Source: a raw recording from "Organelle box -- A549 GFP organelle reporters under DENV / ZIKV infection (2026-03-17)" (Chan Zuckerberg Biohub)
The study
Live A549 human lung adenocarcinoma cells, each well carrying one GFP-tagged organelle marker (NPM1, H2BC21, ACTB, SLC3A2 or G3BP1), were imaged in 3D every 6 hours on an Andor Dragonfly spinning-disk confocal, in two uninfected wells, a Dengue-virus well and a Zika-virus well.

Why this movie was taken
It is one of 8 ACTB fields from Zika well D3, part of a systematic collection and not chosen for an event; 9 Dengue (C3) and 18 uninfected (A3, B3) fields share the marker. Left: GFP-tagged ACTB (actin cytoskeleton marker), maximum projection that may not span the whole cell depth, gamma 0.7, brightest parts can saturate. Right: label-free phase reconstructed from brightfield, one plane. Five frames at 0, 6, 12, 18 and 24 h after the first; filming began a few hours after virus was added, dose not given. 0.353 µm per pixel. No channel reports which cells are infected. Cells can move, divide or detach unseen between frames; bleaching, drift and focus are uncorrected, and fields of one well may overlap.

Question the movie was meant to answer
Do actin signal, cell shape, cell number or phase texture change over 24 h in a Zika-exposed well, and how does this compare with uninfected and Dengue wells?

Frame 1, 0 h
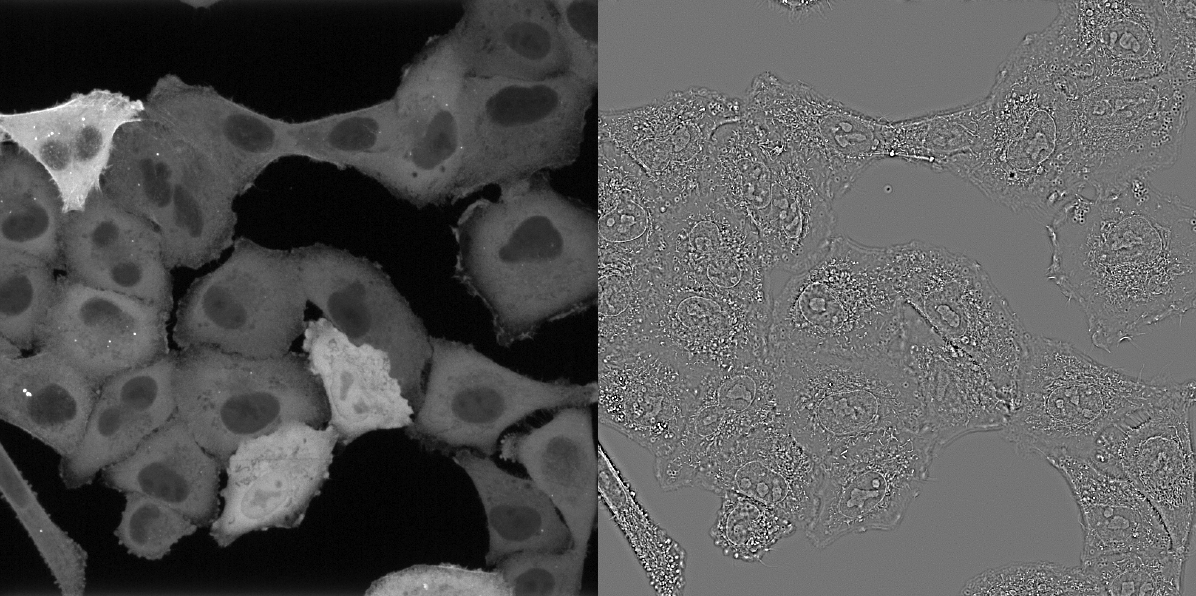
These are A549 lung epithelial cells, whose actin cycles between soluble monomers and filaments that push out the cell edge, carry tension and support contacts between neighbours. GFP-tagged ACTB reports both pools, so the even cytoplasmic glow is probably largely monomer and short filaments, while concentrated edges mark filament-rich protrusions. Zika virus replicates on remodelled ER membranes, and in other work it can also rearrange the cytoskeleton and eventually kill cells. The experiment asks whether actin, shape or cell number changes as that proceeds. No marker identifies infected cells.

A few hours after exposure, the population looks healthy: cells lie flat in joined islands, with intact nuclei and clear nucleoli in phase, and open substrate remains to spread into. Actin forms ruffles and fine spikes along free margins, with few prominent stress fibres. Two neighbouring cells near the island's centre and lower margin are far brighter than the rest, and their signal also fills the nucleus except the nucleoli, whereas most nuclei exclude it. A third bright cell keeps its two nuclei, or two lobes, darker than its cytoplasm, so brightness alone does not explain nuclear entry. Differences in expression, or tag cleaved free of actin, are possible; infection cannot be inferred, and this frame serves as the baseline.

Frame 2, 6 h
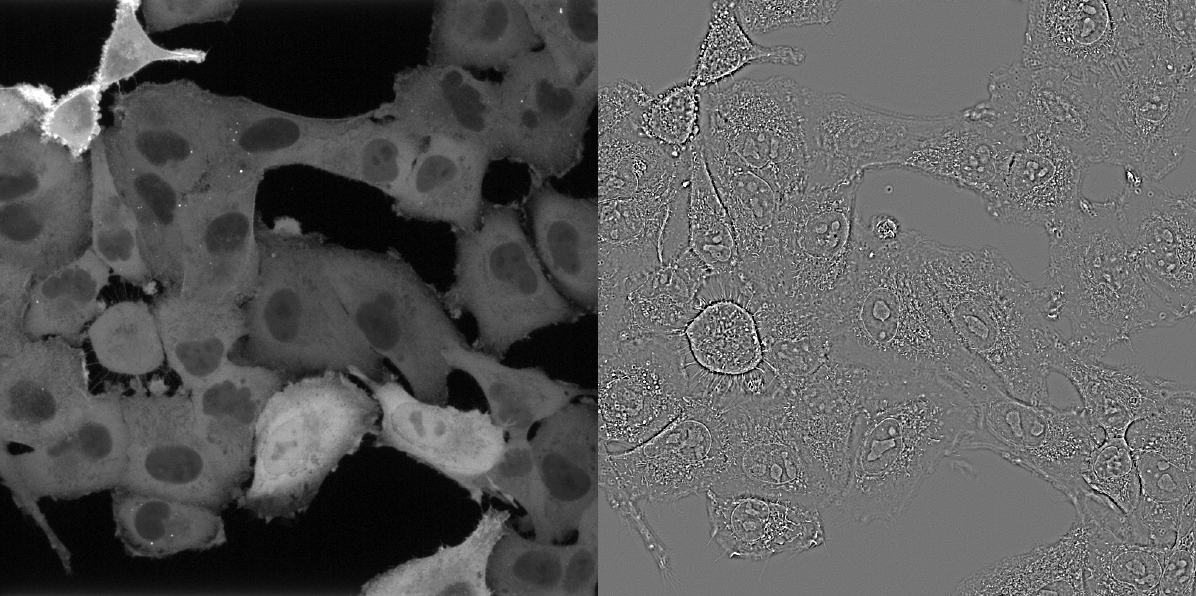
The population is still migrating, spreading and apparently dividing, so the cells show no broad collapse that would suggest virus-induced killing. In the left part of the island, one cell has rounded up while staying tethered by radiating retraction fibres. Its ACTB signal is even, with no dark nucleus, which fits mitosis: the cortex stiffens and the nuclear envelope breaks down, letting cytoplasmic actin mix through the cell. A dying cell could also round up, but this one keeps a smooth, unfragmented outline; the few small actin-rich bodies in the gap around it may be its own remnants or its neighbours' protrusions.

The two bright neighbours keep signal in their nuclei but not their nucleoli, so this state has persisted for at least 6 h. One pushes out a thin, dim lamella; the other has elongated, probably while migrating. The bright cell with paired nuclei is replaced by smaller bright cells, two of them narrowly joined, possibly daughters, though 6 h gaps leave arrivals possible. A small round body beside the island may be a dead cell or fragment; nothing ties it to Zika.

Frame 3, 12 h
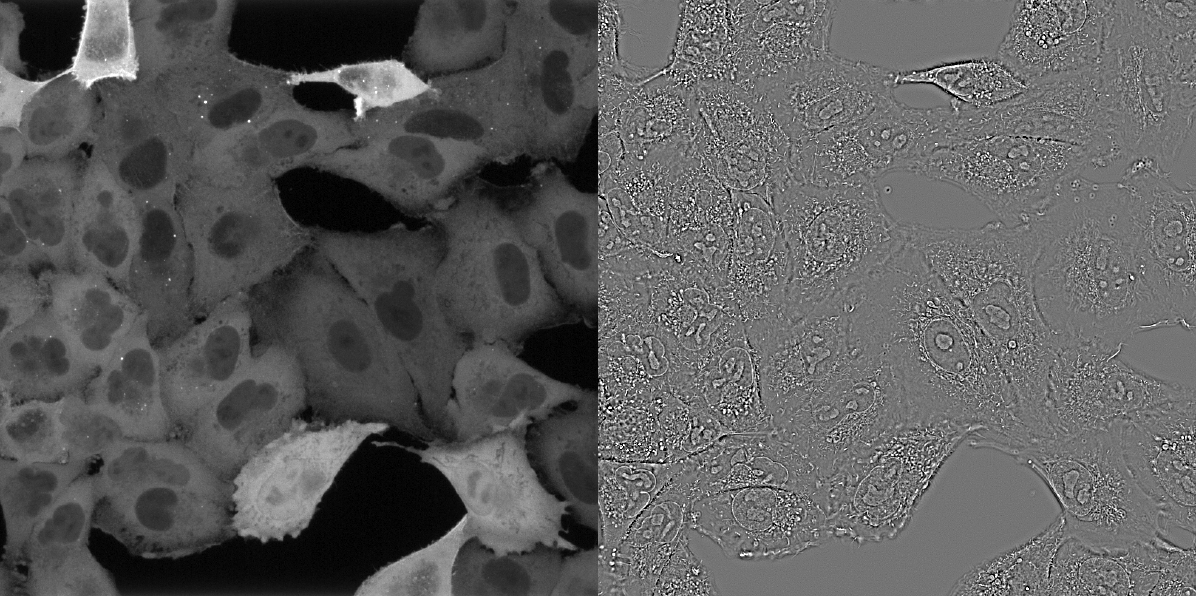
The epithelial cells are still spreading and moving, closing gaps in one place and opening them in another. Above the island's centre, cells have advanced and halved the open space, from about 1,400 to 700 µm², leaving a lens-shaped hole. Lower down, the two bright neighbours have pulled apart: each tapers toward the other, one through a thin tail, probably trailing cytoplasm as adhesions release. The smooth, concave margin of the right-hand cell suggests contractile actin spanning between anchored points. The left-hand cell has lost its dim lamella and now has a short-spiked edge, so that protrusion was temporary. A very bright spindle-shaped cell with a long process now sits across the upper opening. It may be the cell that was extending a process this way from the upper left, which would mean a move of roughly 85 µm in 6 h, or it may have arrived from outside the field.

The rounded cell is gone, and flat cells with intact nuclei fill its area. This fits completed mitosis, although daughters cannot be identified across 6 h. Nuclear ACTB persists in both bright cells, and a dim central cell keeps its lobed nucleus, arguing against apoptotic fragmentation there. There is no widespread rounding or loss to suggest Zika-induced killing, but infection remains possible.

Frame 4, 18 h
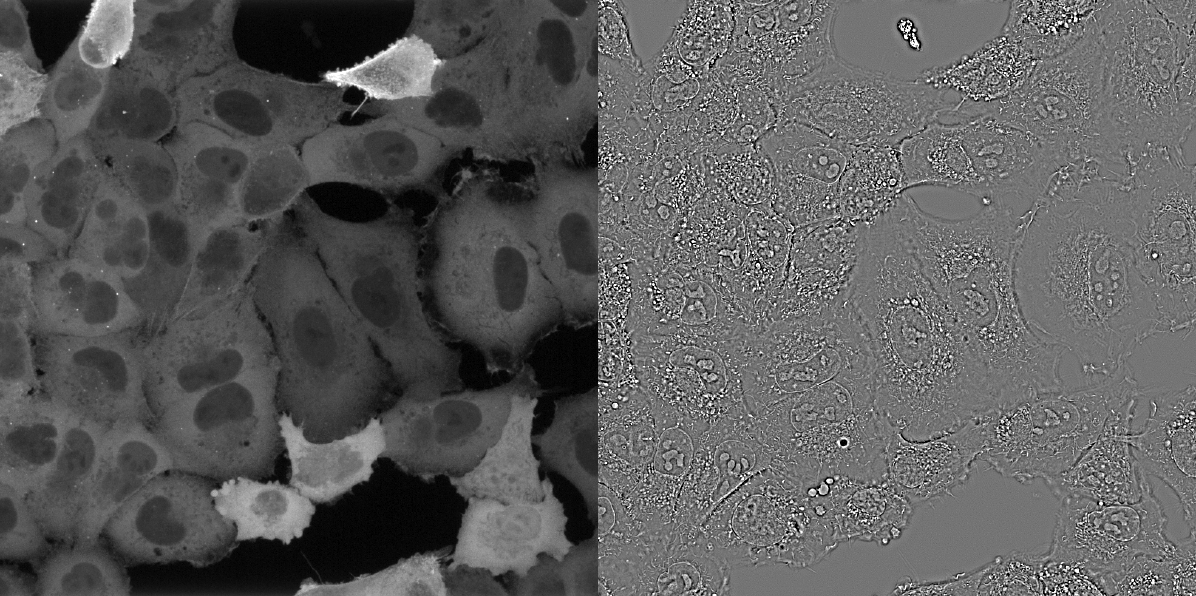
The two bright cells have probably each divided, so this part of the island is still proliferating despite Zika exposure. Where each large cell stood, two smaller bright cells now lie side by side, each pair covering about the area of the single cell before it. Three of the four show a nucleus; the fourth, a tapered cell on the right, has none that is clear. Daughters inherit their mother's cytoplasm and tagged actin, which would explain the similar brightness, although mitosis itself fell between frames and arrivals remain possible. In the left-hand pair, the nuclei now hold only about two-thirds of the cytoplasmic signal, whereas before they matched it. Nuclear envelope reassembly and actin export could have reset it.

To the right of centre, a large cell has drawn away from its left neighbour, opening a narrow gap fringed with actin-rich spikes and strands, probably retraction fibres or remaining adhesions. Its smooth nucleus and spread body argue against death. Above the two dim central cells, the lens-shaped hole has shrunk further. Phase texture has begun to coarsen in the crowded left side, through thicker cells, more granules or a shift in focus. Refractile bodies could be debris or dying fragments, but there is still no widespread virus-like cell loss.

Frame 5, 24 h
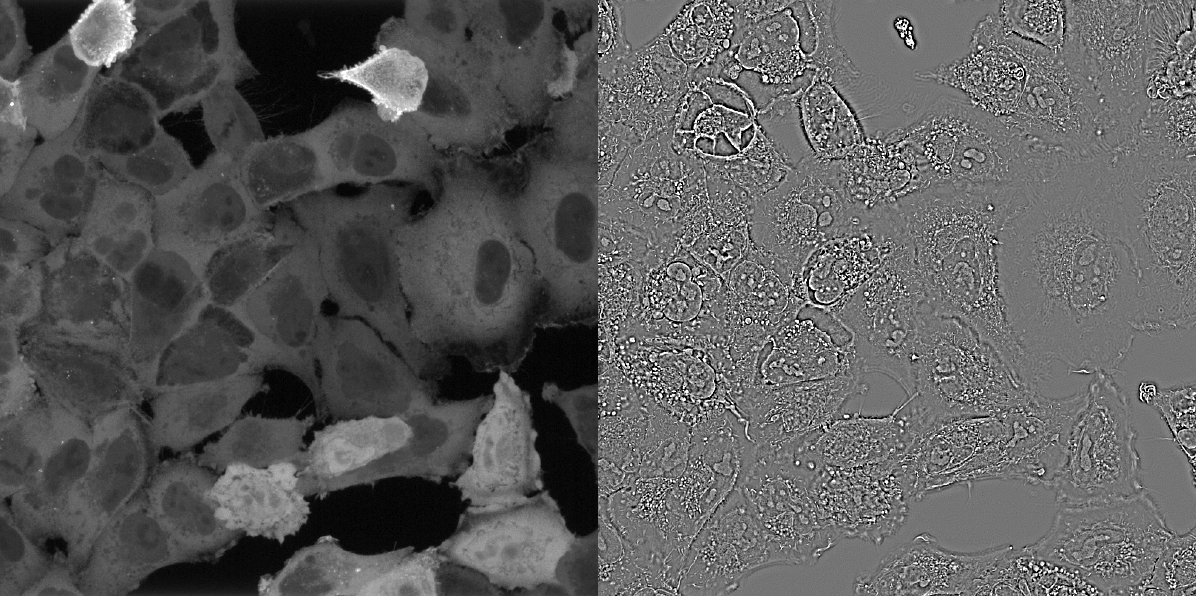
Several cells on the left now contain or border large ACTB-poor compartments, the first change here that looks like virus-induced vacuolation. In phase these are smooth, organelle-free spaces with sharp rims; in one cell near the upper left, thin septa divide them around a granular, nucleus-like core, and in others they form crescents, one crossed by striations. They hold about half the ACTB of nearby cytoplasm but roughly ten times the signal of bare substrate, so they are probably fluid-filled vacuoles rather than open gaps, though thin spaces overlapped by a neighbour are possible. Zika can swell the ER into large vacuoles in other cells [PMC6971992], and infected A549 cells begin to round up about a day after infection [PMC9431523]. Crowding alone explains this poorly: two similarly crowded uninfected fields lack such septate compartments or broad crescents at 24 h. A Dengue field has some, so they are not specific to Zika.

Other cells still cycle and move. Beside the upper opening, where a broad, flat cell with an oval nucleus lay at 18 h, a narrower, thicker cell is probably in metaphase: it has no clear nucleus, and a ragged dark band, probably chromosomes excluding ACTB, crosses its even cytoplasm. Retraction fibres fan over the substrate it vacated. The lens-shaped hole is nearly closed and the large right-hand cell has largely re-met its neighbour, but cells have pulled back to open new holes beside the metaphase cell and below the dim central cells.

In the bright lower cells, ACTB has largely returned to nuclei around dark nucleoli, as if refilled slowly after division. One of them is compact and knobbly, perhaps stressed, and a blebbed, retracted cell at the field's edge may be dying.

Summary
A549 cells use actin to hold neighbours together, push out lamellae and spikes, contract behind moving bodies and round up for division. At 0 h they formed flat, joined islands with open substrate between them. By 6 h one tethered, rounded cell was probably in mitosis, and by 12 h flat cells occupied its place. The two bright neighbours separated by 12 h and had probably each divided by 18 h. Migration, spreading and probable division raised cell cover from about 67% to 87% by 18 h and nearly closed the central hole by 24 h, while a gap beside the large right-hand cell opened at 18 h and largely re-closed. Cover then stopped rising. At 24 h another cell was probably in metaphase, yet several neighbours held or bordered sharply rimmed, ACTB-poor compartments, probably vacuoles, new holes opened between cells, one bright cell was knobbly and a cell at the field's edge was blebbed. The population therefore stayed attached, motile and apparently proliferative, with probable stress appearing late. That stress fits infection, but no infected cell is identified.

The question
This movie and a few comparison fields answer the question partly. Cells become more crowded from 0 to 18 h without widespread loss, and uninfected fields fill in too. Shapes change throughout, mostly as expected of moving and dividing cells. The clearest departure is in phase texture: strongly textured area rises from about 3% at 0 h to 5% at 12 h, 10% at 18 h and 20% at 24 h. Two other Zika fields end near 21%, a Dengue field near 12%, and two uninfected fields of similar cover at 2 to 4%. ACTB-poor compartments with sharp rims accompany this here, in another Zika field and in the Dengue field, but such septate compartments or broad crescents were not seen in the two uninfected fields at 24 h. This favours a virus-associated effect over crowding, and not one unique to Zika. One well per virus, possibly overlapping fields and uncorrected focus limit the claim. Typical ACTB brightness falls about 14% here, 18% in a second Zika field and 6 to 7% in the uninfected fields, but changing cell mix and bleaching prevent a firm conclusion.

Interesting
1. The two brightest lower cells hold ACTB in their nuclei but not nucleoli from 0 to 12 h; at 18 h, after probable division, the left-hand pair's nuclei hold only about two-thirds of the cytoplasmic signal, and by 24 h nuclear signal has largely returned in the bright lower cells. Slow re-import into newly formed nuclei would explain this better than freely diffusing cleaved GFP, although cell thickness affects the projection. I am confident of the pattern and less sure of lineage. Frequent imaging, a nuclear marker and a blot for free GFP would test it.

2. The ACTB-poor compartments at 24 h are organelle-free, and in one cell near the upper left thin septa divide them around a granular core. Swollen ER vacuoles are my leading guess, since Zika can induce them in other cells [PMC6971992]; contraction gaps or one cell engulfed by another are less likely. The change is clear, its cause uncertain. Membrane, ER and lysosome markers in 3D, with viral-antigen staining, would separate these.

3. Several left-hand cells have lobed or paired nuclei, some already at 0 h, and such nuclei are also common in the uninfected fields, so infection need not cause them. Failed cytokinesis or normal A549 variation is likely. DNA labelling, lineage tracking and counts across wells would test this.

